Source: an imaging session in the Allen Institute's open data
# The shallowest VIP cells of visual cortex mark the first sight of a picture

Four and a half minutes into its task, a mouse had met seven of eight new pictures, and the inhibitory VIP cells just under the surface of its visual cortex had already gone quiet. Then the eighth picture appeared. Within a few seconds those cells were eight times as active as before, the highest level that any picture drew from them all day. When the same picture came back less than a minute later, it drew about a third as much, the steepest drop among the eight.

VIP cells lying a little deeper made much less of that moment. They responded strongly an hour later, when a short film began to loop, and dropped away on its second pass, while the shallow cells barely stirred. In this mouse, two largely separate sets of VIP cells answered the new pictures and the start of the film, and both responses faded with repetition.

## The cells and the experiment

VIP cells are interneurons named for the vasoactive intestinal peptide they make. Other work has shown that they mainly inhibit somatostatin interneurons, which in turn inhibit the dendrites of pyramidal cells. Active VIP cells are therefore thought to open the local circuit to its inputs. They are recruited by running. In the task used here they are driven by novel pictures and suppressed by familiar ones (Garrett et al., 2020, eLife). That comparison was between whole sessions. This recording shows the first minutes of acquaintance, picture by picture.

The mouse was a six-month-old male, head-fixed on a running disc and trained on a different set of pictures. A picture flashed for 0.25 s every 0.75 s, at least ten times in a row, and the mouse earned water by licking when it changed. The first five changes brought free water. One series of flashes is called an encounter below, and the hour held 289 of them. Two hundred flashes were left out at random. Five minutes of grey screen came before and after the task, and a 30-second film, played ten times, ended the session. The mouse caught 52 of 65 changes in the first 20 minutes, then lost interest and earned nothing after minute 36. It ran for 82% of the task.

Calcium signals were imaged nine times a second in primary visual cortex (V1) and the neighbouring lateromedial area (LM). Of 102 apparent cells, 26 were set aside, mostly as optical echoes of cells in another plane. The remaining 76 comprise 37 **shallow** cells, at 69 and 87 µm, near the border of layers 1 and 2, and 39 **deeper** cells, at 142 to 276 µm in layer 2/3. Activity is given as the percentage rise of fluorescence above a cell's resting level (ΔF/F), and differences in it as points. Values near 10% are close to silence.

## Shallow cells surge for each new picture, then fade

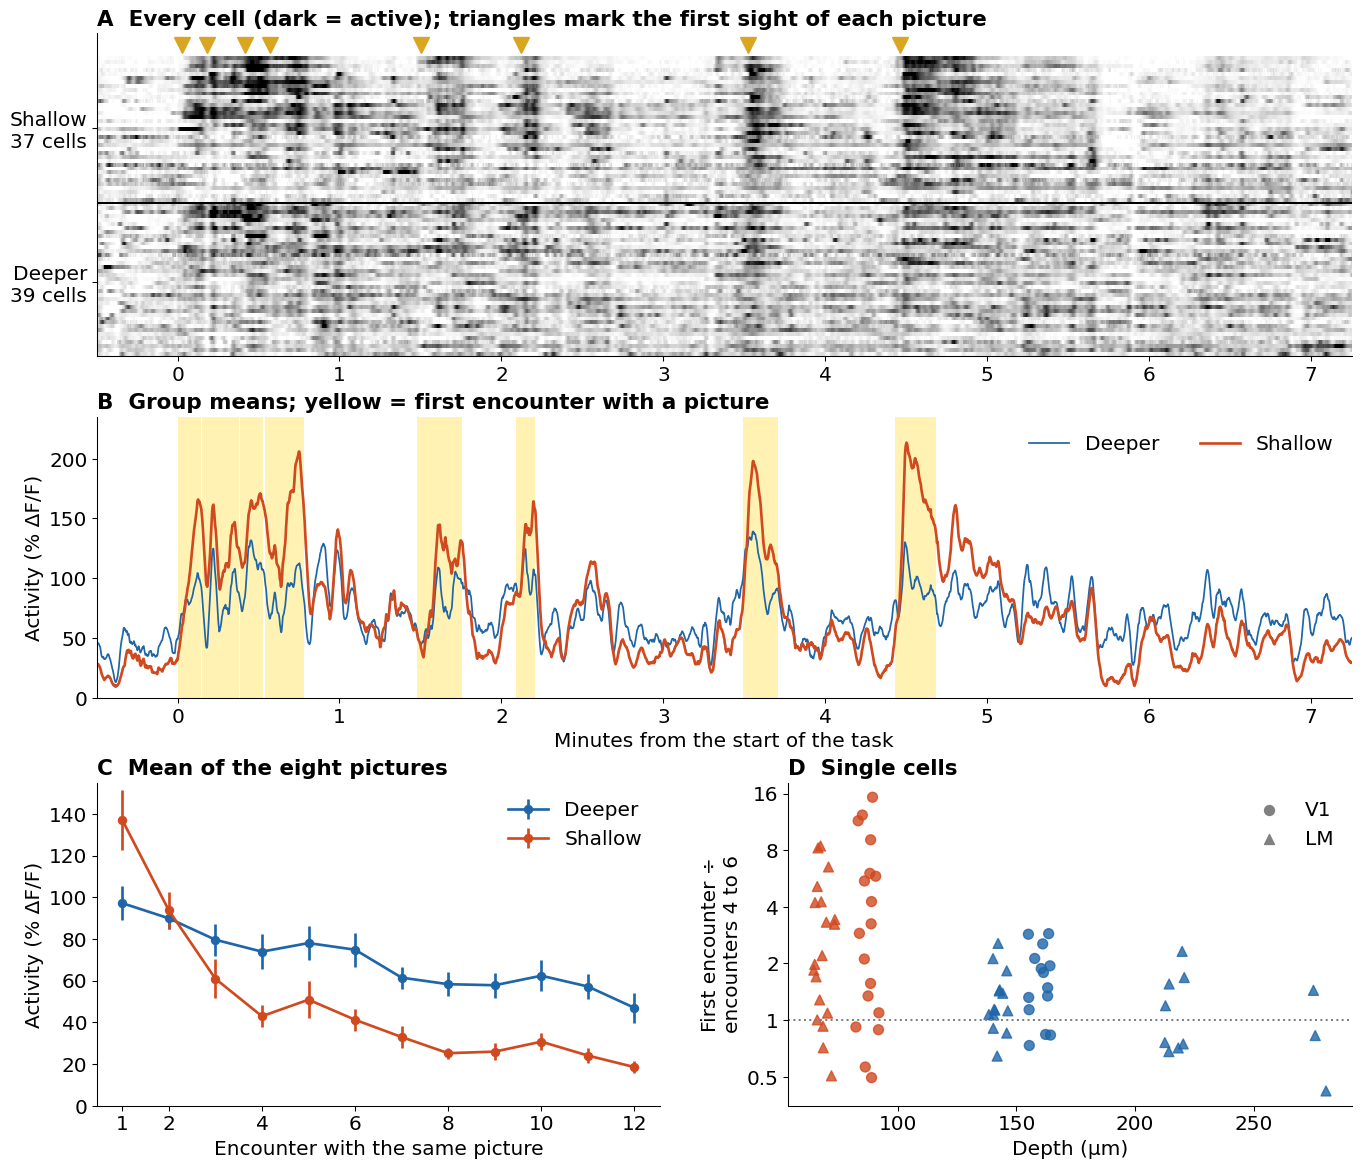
The shallow cells averaged 137% during the first encounter with a picture, measured over its fourth to tenth flashes. They averaged 94% on the second encounter, 61% on the third and 43% on the fourth (panel C). About half of the early excess was thus gone by the second encounter, when the mouse had typically seen the picture for 18 flashes, or 4.5 s in total. In the last half hour the level was 25%, close to the 23% seen on the grey screen just before the task. All eight pictures showed the effect, with first encounters 1.7 to 6.9 times as strong as encounters four to six.

The fading belonged to each picture separately. By chance, two pictures did not turn up until 3.5 and 4.4 minutes had passed. They lifted the shallow cells from 44% to 181% and from 24% to 191%, the two highest values of all 289 encounters (panel B). Over the first quarter of an hour, the identity of a picture and the number of times it had been met predicted 63% of the variation in held-out encounters. Identity and elapsed time predicted only 28%.

Behaviour does not account for the surge. The mouse ran slightly slower during first encounters than during later ones, at 31 against 38 cm/s, and its pupil differed by less than 1%. It missed one of the two latecomers and was rewarded for the other, yet the cells answered both alike. The effect survived allowance for licking, water, gaze and brain movement. The surrounding tissue changed by 3 points where the cells changed by 92, and the cells' resting brightness held steady over those minutes.

Only some cells took part. Twenty-three were consistently more than twice as active at first sight as on encounters four to six, and the strongest was 15 times as active. Twelve cells passed the same test on the second encounter and five on the third. The 23 first-sight cells were not choosy, and the typical one surged for seven of the eight pictures. They made up 18 of the 37 shallow cells but only 5 of the 39 deeper ones (panel D). Over the same encounters the deeper group fell modestly, from 97% to 76%. The depth difference was clear in LM and only a trend in V1, and ten shallow cells showed little or no surge.

A cell that has stopped answering seven pictures and still answers the eighth is not fatigued. The memory presumably lies in its inputs, or in synapses that each picture uses separately. Work in the whisker cortex has described superficial VIP cells that fire in bursts and carry unusually short-lived spines on their layer 1 dendrites (Georgiou et al., 2022, Communications Biology). Layer 1 is where feedback from higher areas arrives. My guess is that the first-sight cells belong to this type, and that each picture rapidly weakens the excitation it sends them. Depth is the only evidence here for that identity.

## Deeper cells answer the first pass of a film

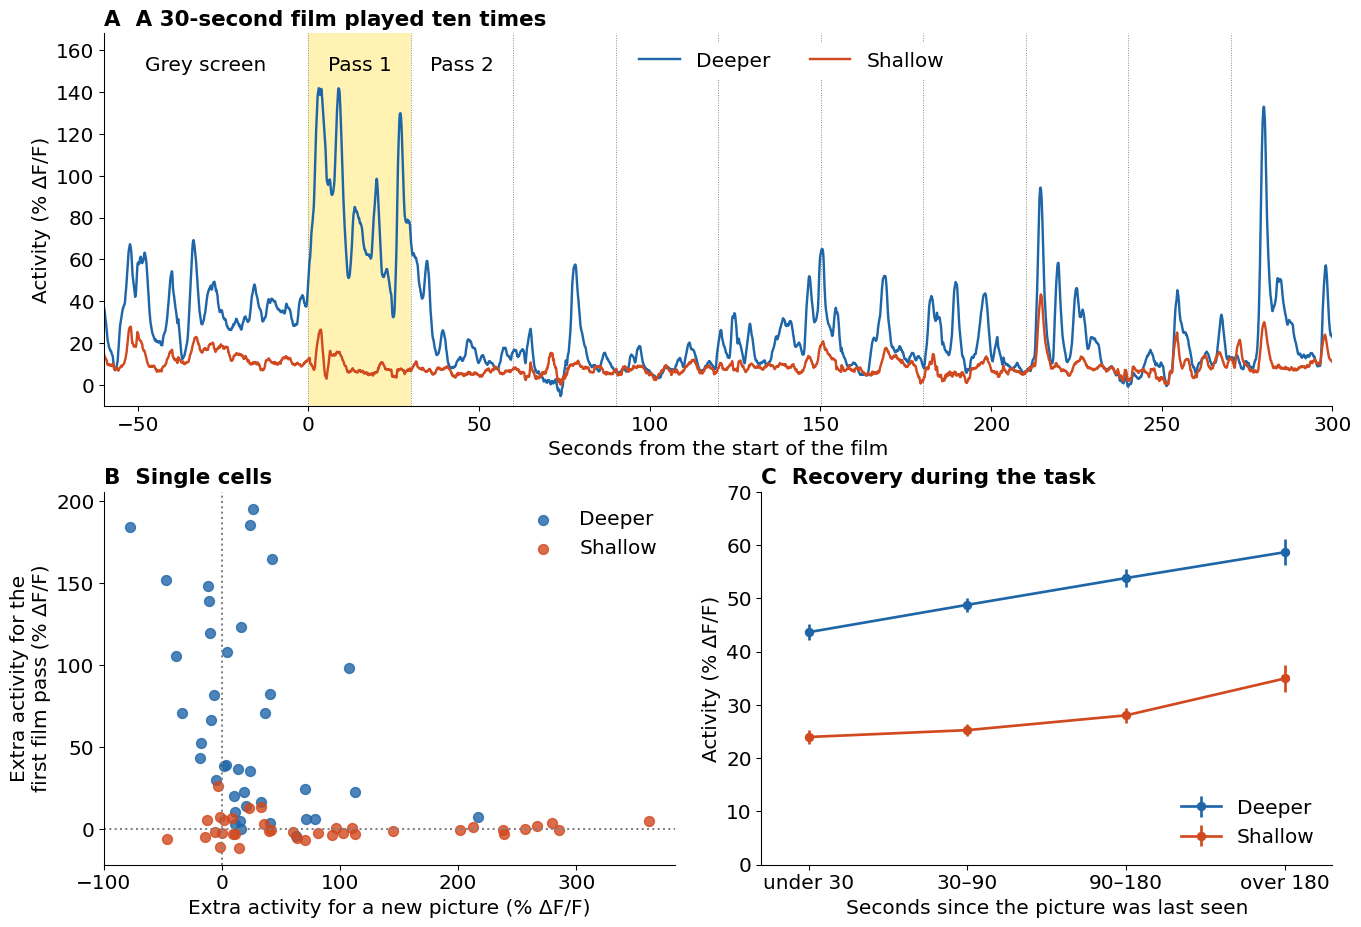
When the film began, the deeper cells rose from 30% on the grey screen to 85% for the first pass. They fell to 22% on the second pass and, despite occasional bursts, averaged 20% over all nine repeats, less than with nothing on the screen (panel A). The response waned during the first pass but flared to 88% in its last five seconds. It collapsed within about ten seconds of the scenes starting to repeat. Running speed was 40 and 39 cm/s on the two passes, and pupil size differed by about 1%.

The shallow cells stayed at 9% on both the first pass and the repeats. They had not been lost from view, since 34 of the 37 still produced large calcium events in the last quarter of an hour of the recording. In all, 27 of the 39 deeper cells were at least twice as active on the first pass as on the repeats, with that pass their strongest and well above their grey-screen level. No shallow cell was. Only two cells belonged both to this group and to the 23 first-sight cells. Plotted against each other, the two responses form an L (panel B).

Neither group needed a new scene to become active. In the first 30 s of the recording, with the screen grey, the deeper cells averaged about 120%, more than for the film, before settling to 35% within two minutes. The shallow cells fell from 62% to 24%. The cause of that opening surge is unknown.

One guess is that the groups consult different memories. The pictures had never been seen before. The film routinely closes these imaging sessions, so the mouse had very probably seen it on earlier days. Shallow cells might then favour "never seen", and deeper cells "not seen lately". But the film also moved, came late and carried no reward. The deeper cells may simply adapt to motion or, as the opening surge suggests, react for half a minute or so to a change of circumstances. A film started only once cannot settle the matter.

## A few minutes of absence restore part of the response

The task offers a separate test of recent memory, because pictures returned after irregular absences. After the first ten minutes, the deeper cells averaged 44% for a picture seen within the last 30 s and 59% for one absent for more than three minutes. The shallow cells went from 24% to 35% (panel C above). Both trends held with picture, time, running and pupil taken into account.

Both groups therefore track how recently a picture was seen, which counts against a strict division of labour. They regained similar amounts, 15 and 11 points, but the shallow cells had lost far more. A long absence made good about a quarter of the deeper cells' loss since first sight and a tenth of the shallow cells'. Two processes probably overlap. One is an adaptation that wears off over minutes, as depressed synapses might, and it affects both depths. The other is a larger, more durable loss that falls mainly on the shallow cells. How long it lasts unrefreshed is unknown, since no picture stayed away for more than 11 minutes.

## The lasting activity says which picture is showing

VIP cells did not become blind to the pictures. Fifty of the 76 were excited by repeated flashes, peaking about 0.2 s after onset, and four were suppressed. A change of picture drew three times the response of the flash before it, 13 points against 4. Between the first and last quarter hours, the response to repeats shrank from 12 points to 3 and the response to changes from 21 to 9. Growing familiarity, the mouse's loss of interest and a gradual dimming of the cells cannot be separated in that slow decline.

These flash-locked ripples rode on a much larger sustained level, and that level depended on the picture in 70 of the 76 cells. Tuning was broad. Median sparseness was 0.20, on a scale where 0 means equal activity for all pictures and 1 means activity for only one. But the cells had different favourites and largely kept their tuning through the hour. A few seconds of their joint activity identified the picture in 99% of 222 held-out encounters, against 12.5% by chance. The deeper cells alone reached 97% and the shallow cells 79%. Running, pupil and gaze together did no better than chance. The surrounding tissue identified the picture almost as well as the cells, but its signal was about one-seventeenth the size.

Each VIP cell probably pools a broad but biased sample of nearby excitatory cells. If so, the disinhibition it delivers has a different spatial pattern for each scene.

## The cells fall quiet when the mouse stops, even for water

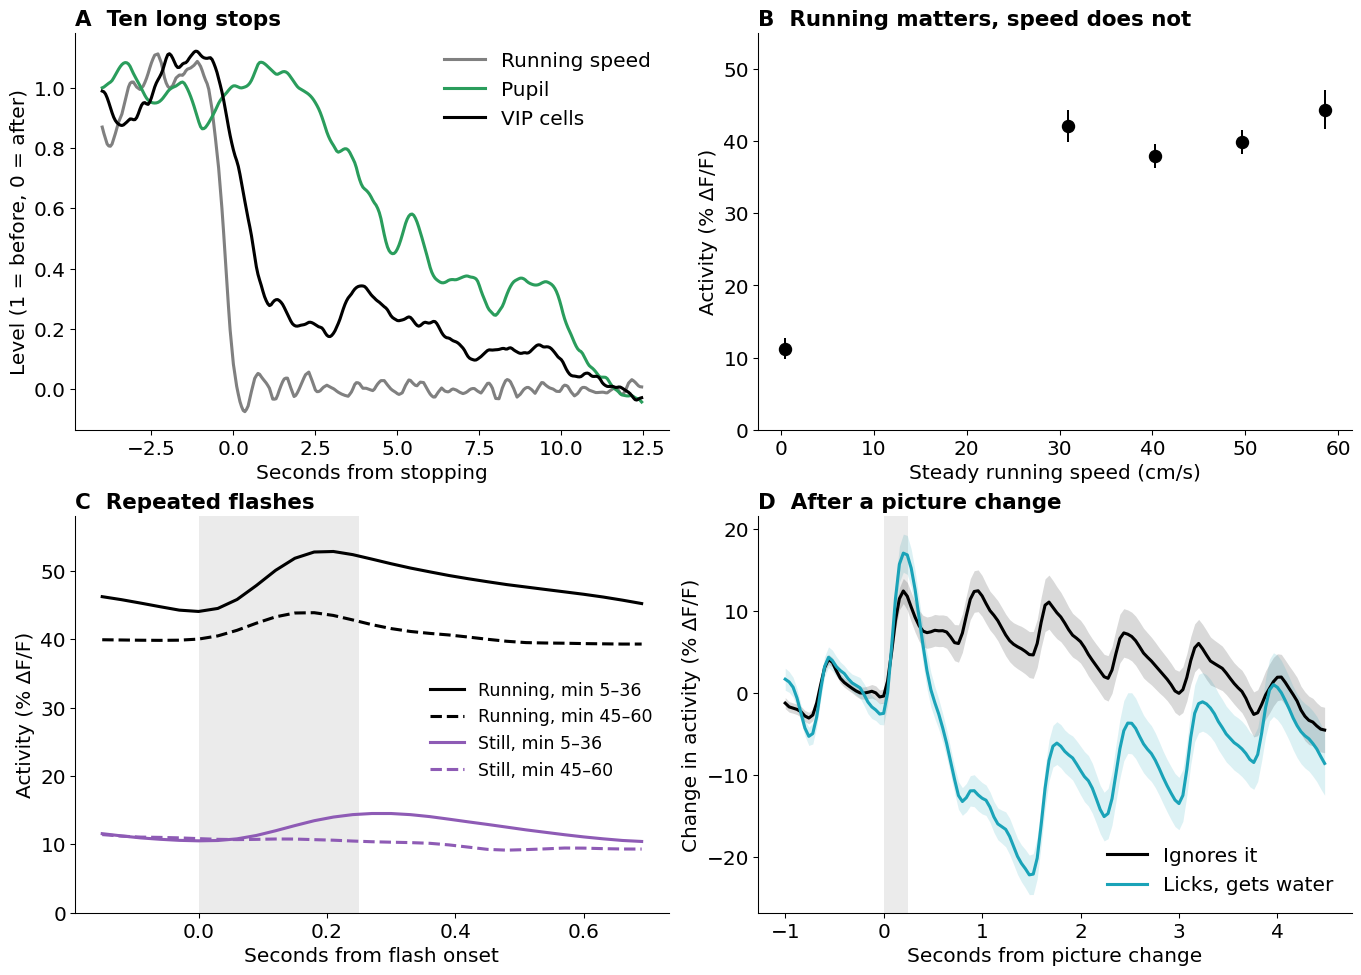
Between minutes 5 and 36, the cells averaged 49% while the mouse ran and 12% while it stood, and 72 of the 76 were more active during running. Above about 30 cm/s, speed hardly mattered: activity lay between 38% and 44% up to nearly 60 cm/s (panel B). Running alone was not enough, however. During the film's repeats the cells averaged only 15% at a full run, against 11% at rest.

The cells followed running more closely than they followed the pupil. Ten times the mouse stopped for 13 to 36 s and touched the dry spout irregularly, without its usual licking rhythm, perhaps while grooming. The VIP cells completed half of their fall about half a second after the stop, whereas the pupil took nearly five seconds (panel A). In brief pauses late in the task the mouse left the spout alone, and its pupil narrowed but stayed wider than during early running. The cells fell just as far, from 41% to 10%. Standing cut the flash response by more than half early on and abolished it late (panel C).

Reward did not rescue the cells. When the mouse slowed to collect water, 46 cells lost activity and two gained a little. The average drop was 18 points, compared with 13 for unrewarded licks, which interrupted running more briefly. After a change that the mouse ignored, activity stayed up (panel D). The initial response was larger for caught changes, but not reliably so once picture, time and the preceding response were considered.

This contrasts with the early learning of an auditory task, in which reward recruited most VIP cells across the cortex (Szadai et al., 2022, eLife). Here the mouse was well trained and braked from a run to drink, so a modest reward signal could be buried under the loss of running drive. That drive may be cholinergic. Axons from the basal forebrain in visual cortex report whether a mouse is running better than how fast (Yogesh and Keller, 2024, eLife), which matches the plateau seen here. Acetylcholine was not measured in this session.

## A minority fills the gaps from the start

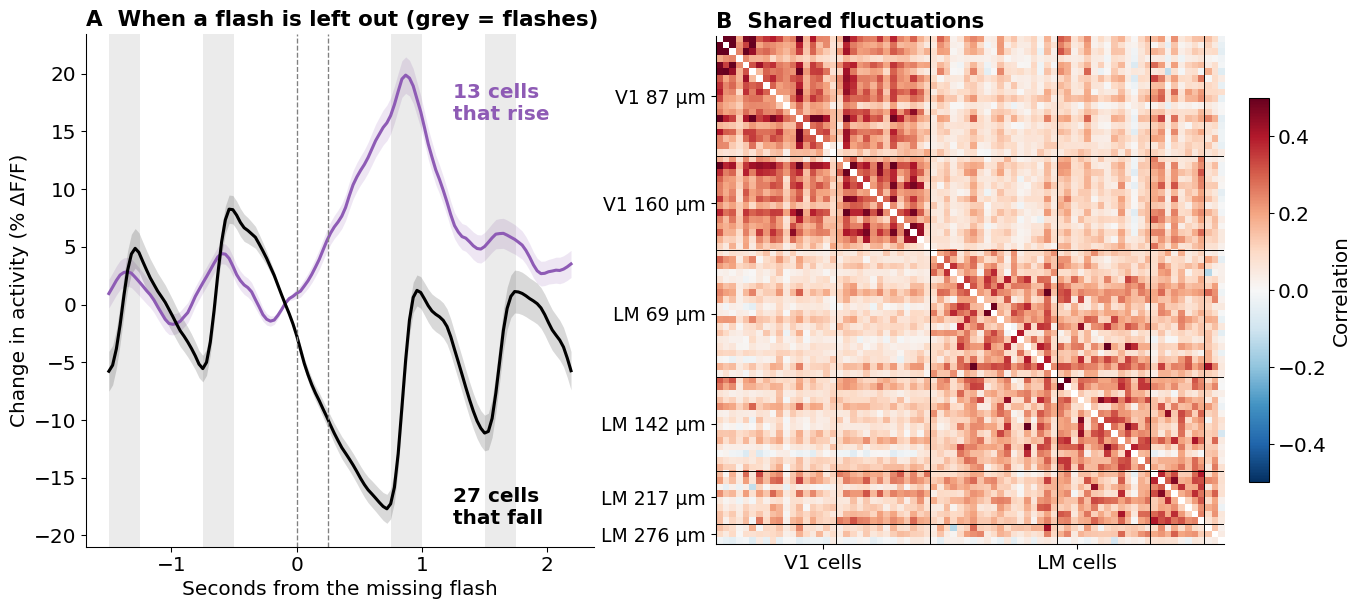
When a flash was left out, 27 cells continued to decay, as cells driven by the flashes should. Thirteen did the opposite and climbed by about 14 points before the next flash (panel A). Six of the 13 lay in the shallow V1 plane, and only four were first-sight cells.

Such ramps are known as a mark of familiar pictures and are weak with novel ones (Garrett et al., 2020). Yet five cells already ramped reliably in the first 15 minutes. The ramps grew from 10 points in the first half hour to 18 in the second, though the growth was smaller and uncertain when only running periods were compared. The mouse had met omissions in seven earlier sessions, so these cells may carry over an expectation of the rhythm. More simply, they may escape from an inhibition that each flash renews. On average their rise began slightly before the missing flash was due, which fits either account and argues against the omission itself as the trigger.

## Neighbours share slow episodes, and almost no cell is idle

These cells worked in episodes lasting seconds. The median cell crossed 50% ΔF/F about four times a minute, in episodes that lasted 2.7 s and peaked near 80%. Such episodes filled 45% of the task for the median deeper cell and 16% for the median shallow cell. The shallow cells were dimmer, which exaggerates that gap, but judged against their own peaks they were still active only half as often.

Five cells, all shallow, had no consistent response to repeated flashes and no rise at changes or gaps. Three of them nevertheless varied their sustained level with the picture. A fourth was among the strongest first-sight cells, eight times as active for a new picture and almost silent otherwise. That leaves one cell with no detectable relation to anything shown. Cells that never lit up would not have been found, so truly silent VIP cells are uncounted.

Pictures, behaviour and slow trends together predicted only 20% of the median cell's variation from flash to flash. Part of the remainder was shared, and 97% of pairs were positively correlated (panel B). The sharing was strongest locally. Correlations averaged 0.23 within a plane, 0.17 between depths of one area and 0.09 between V1 and LM, against zero when the traces were shifted in time. Within a plane they fell from 0.28 for cells under 75 µm apart to 0.17 beyond 250 µm.

First-sight cells kept a mild affinity for one another long after the novelty had passed, at 0.20 against the 0.15 expected from their planes. Four of them in shallow V1, lying 43 to 148 µm apart, were correlated at 0.43 to 0.60 and included the three strongest first-sight cells of the session. They looked like a small assembly with a common input, although coupling among VIP cells could also bind them. Across areas, sharing a depth added almost nothing.

## What this suggests

In this one mouse, running raised VIP activity about fourfold during the task, the picture set which cells were most active, and the history of that picture set how strongly. History acted most sharply just beneath the cortical surface. If those cells release pyramidal dendrites from inhibition, as VIP cells generally are thought to, each new picture may open a window for plasticity that mostly closes within three encounters. Neither that release nor any resulting learning was recorded here. The depth difference rests on six imaging planes, eight first sightings and one film, and a never-seen film shown late in a session would be its most direct test.

